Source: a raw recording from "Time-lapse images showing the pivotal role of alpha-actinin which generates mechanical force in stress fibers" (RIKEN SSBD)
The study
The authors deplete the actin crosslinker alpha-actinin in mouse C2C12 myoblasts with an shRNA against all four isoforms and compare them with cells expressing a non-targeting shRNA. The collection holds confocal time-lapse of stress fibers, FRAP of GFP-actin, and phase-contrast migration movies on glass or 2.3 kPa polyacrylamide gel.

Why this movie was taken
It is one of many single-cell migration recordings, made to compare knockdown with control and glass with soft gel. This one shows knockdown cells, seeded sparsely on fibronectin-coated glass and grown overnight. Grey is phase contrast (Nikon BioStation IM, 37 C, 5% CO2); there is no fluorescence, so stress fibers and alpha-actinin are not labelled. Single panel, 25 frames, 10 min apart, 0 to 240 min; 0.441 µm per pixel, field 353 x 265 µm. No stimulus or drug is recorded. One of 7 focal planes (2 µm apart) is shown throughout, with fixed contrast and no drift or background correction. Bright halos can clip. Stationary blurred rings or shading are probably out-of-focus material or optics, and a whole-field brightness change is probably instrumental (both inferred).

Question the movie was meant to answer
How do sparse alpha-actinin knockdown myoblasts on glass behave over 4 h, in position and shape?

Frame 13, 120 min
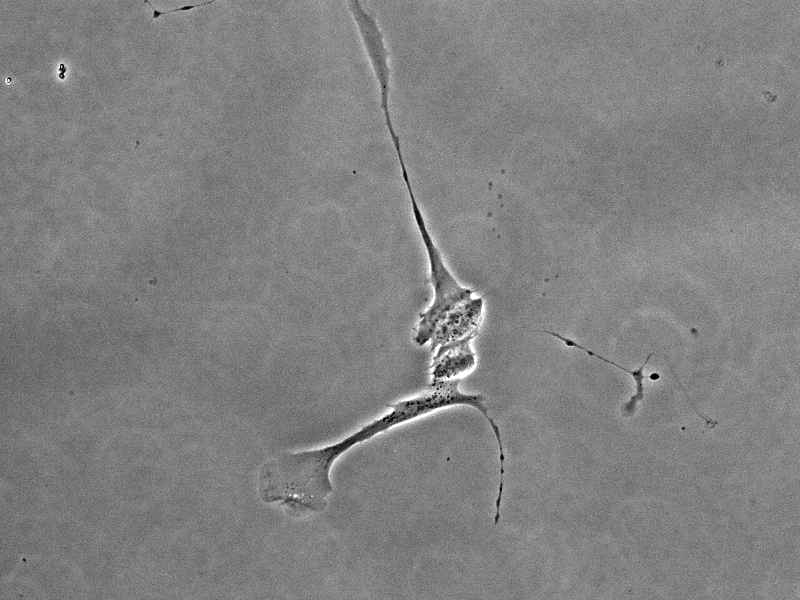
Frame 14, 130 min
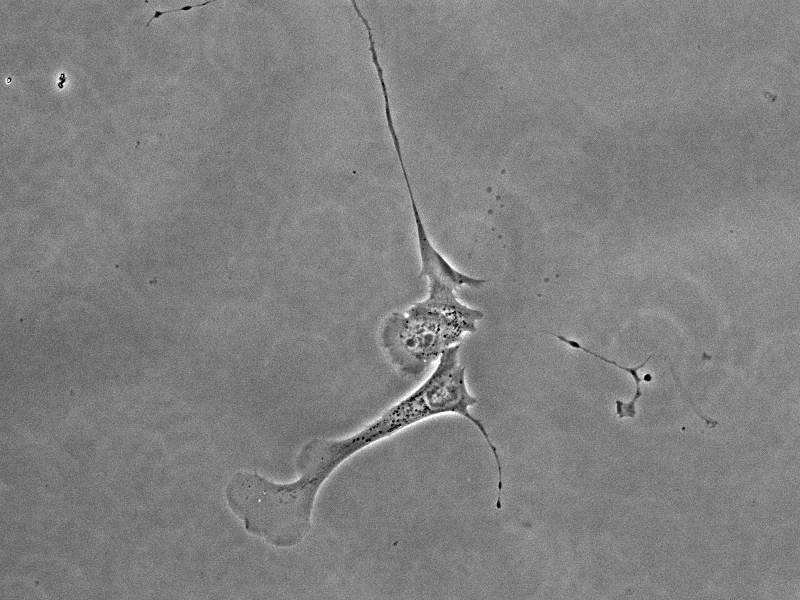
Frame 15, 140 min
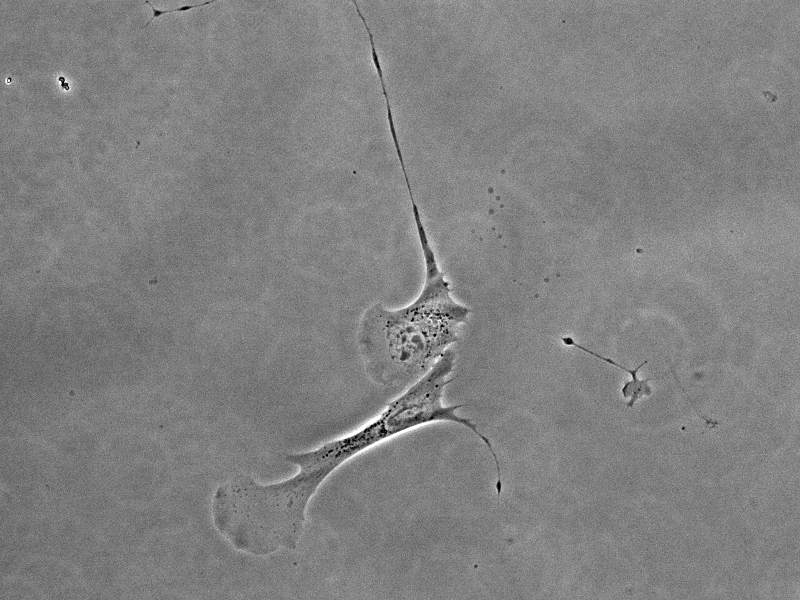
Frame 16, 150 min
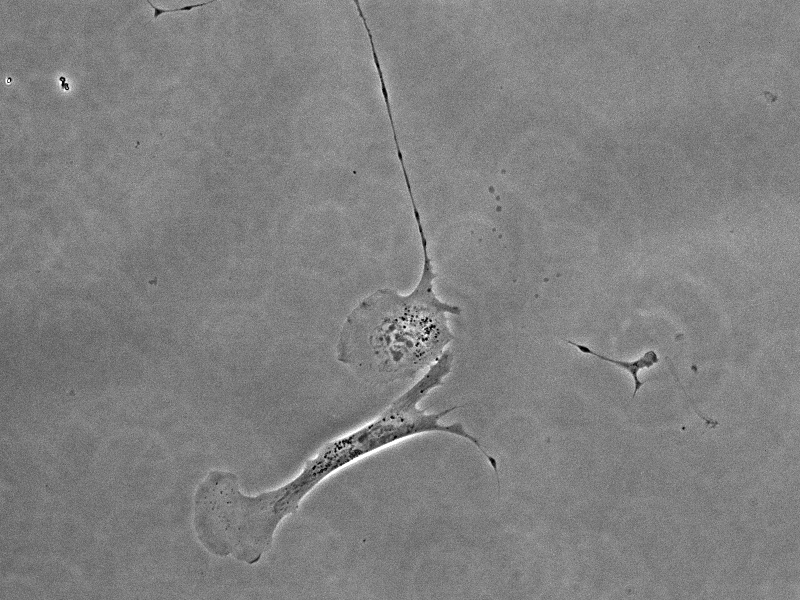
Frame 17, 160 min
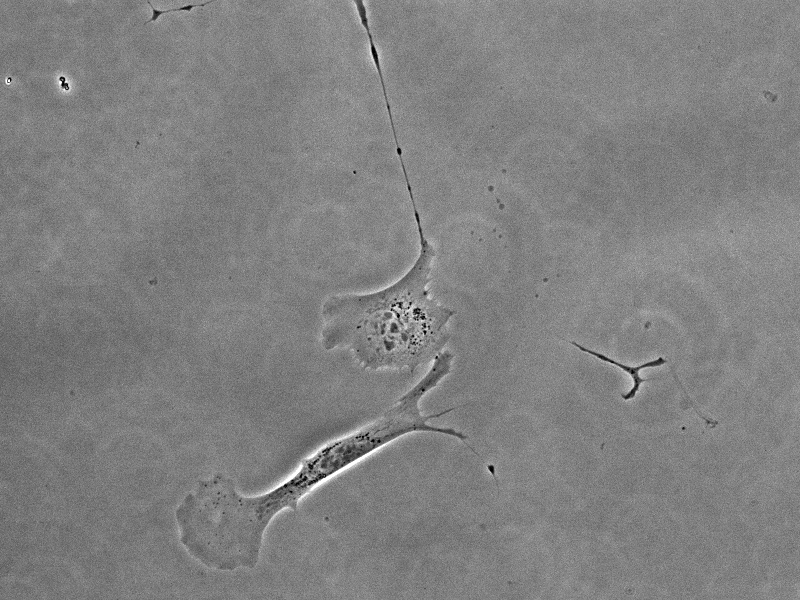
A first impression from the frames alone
Division leaves behind an apparently anucleate fragment that keeps spreading and recoiling for two hours. Seen: with no visible link to a daughter from 120 min, the arm rounds and flattens its tips, becomes Y-shaped at 160 min, grows a pad at 180-200 min, and contracts to a rod by 230-240 min. Known: enucleated pieces of some cells can crawl. Inference: the arm has its own actin, adhesion and energy supply. The unusual point is that incomplete mitotic rounding, not surgery or drugs, seems to make the cytoplast. If common, arm-bearing cells would lose working cytoplasm at each division. A thread below resolution is possible.

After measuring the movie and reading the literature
Arm left behind at division stays active
In the one arm-bearing knockdown cell seen dividing, one of its four remaining arms was left behind with no visible nucleus and kept spreading, branching and contracting for two hours with no detectable thread to either daughter, although a very fine thread could have been missed.

What is missing comes first: phase contrast cannot test cytoplasmic continuity or DNA, and no thread test here rules out a very fine tether.

In one knockdown division, one of four arms was left behind. At 90 min the right arm had thinned to a beaded process; at 110 min a faint thread still ran between it and the lower daughter, and from 120 min no link is evident by eye. The piece then formed pads, became Y-shaped, spread and contracted into a rod by 240 min. The first reader's description is correct.

The tether evidence is mixed. Within 18 µm of the tip, line scores beat background in 9 of 13 frames, perhaps because of a short stub. A test over the whole gap scored high in 13 of 13 frames, but its path could follow the cells themselves and it cannot be read either way. A stricter test in the empty corridor between the bodies gave 1.9-3.3; in most frames its best path did not point to the tip and followed specks. Implanted threads show that it detects one as dark as a nearby reference thread, usually, and misses one half as dark. The lower arm also warns of false gaps: it looked separate at 100 min and was joined at 110 min.

The activity is better shown. Pads and branches recur in changing directions while the lower arm's remnant stays an inert bead. Outline overlap is 0.09-0.54, against 0.73-0.94 for the bead, though thin shapes exaggerate this. The piece is at most about 7 µm wide with no nuclear outline.

Could the display have made it? Drift is at most 0.3 pixel and no averaging was used. But one of seven focal planes is shown and frames are 10 min apart, so a tether in another plane, or a brief reconnection, would be lost. The shape changes cannot come from this.

Cause is untested. Timing favours division, but 3 of 3 other knockdown movies hold isolated strands with no division seen, and one control division kept its arm. Nothing can be said about alpha-actinin.

The source article was unavailable; the record and the authors' review do not describe this in what was read. The nearest opened paper, PMC7619237, shows cells keeping protrusions through mitosis; PMC7614879 shows mitotic severing of retraction fibers; PMC5206284 describes moving nucleus-free fragments. What remains new is one example joining these at an ordinary division. A cytosolic tracer, a DNA stain and counts per division would settle it.

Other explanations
1. Fine membrane tether persists, about 0.26. For: near-tip signal in 9 of 13 frames; poor sensitivity below the reference depth; the lower arm's false gap; only one focal plane shown. Against: daughters retreat 54-66 µm with no visible track.
2. Passive recoil or beading of a dead strand, about 0.03. For: ends as a rod; a strand in another knockdown movie beads and recoils. Against: new pads and branches appear repeatedly, while the lower-arm bead in the same field is inert.
3. Part of another cell or a nucleated microcell, about 0.01. Against: continuous origin and 7 µm width. A micronucleus is not excluded.
4. Drift or display artefact, below 0.01.
Rival on cause: shedding unrelated to mitosis, about 0.35 if the fragment is real. For: isolated strands in 3 of 3 other knockdown movies with no division seen, one of them active, though their origins are unknown. Against: loss of the link follows rounding and cytokinesis within about 20-30 min.

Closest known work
Nearest opened: PMC7619237 (keyword passages). Same: elongated cells keep protrusions through mitosis and round less. Differs: no severed, motile fragment in the passages returned.
PMC7614879 (opened, passages). Same: retraction fibers severed by mitotic contraction, in Ras-V12 cells. Differs: thin fibers, and no surviving active fragment in the passages returned.
PMC5206284 (opened, passages). Same: nucleus-free keratocyte fragments move. Differs: drug-made fragments; a modelling paper.
PMC7500557 (opened, passages). Same: cites nucleus-independent 1D/2D migration. Differs: artificial enucleation.
PMC4552846 and PMC12341899 (abstracts only): cut or enucleated cells that bleb or locomote.
PMC3972233 (opened, no match).
From memory, untested: fibroblast microplasts, neutrophil cytokineplasts.
Left as new: one example in which the active fragment appears at an ordinary division. The literature search was short.

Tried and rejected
First segmentations cut off part of the arm or included shading, so shape numbers use frames 18-25 only. The first straight-line tether test failed its positive control. The near-tip test covers only 18 µm and is raised by something at the tip, so it does not show absence. The full-gap test is not interpretable, because its path could follow the bodies themselves. The corridor test is valid but insensitive below the reference thread's depth. A noisy bead control (0.33-0.39) was redone with a clean mask (0.73-0.94). The lower arm as a second active fragment was rejected: it was rejoined and left an inert bead. Knockdown specificity was dropped as untestable. The earlier draft's statement that no track crosses the gap was too strong and is narrowed here.

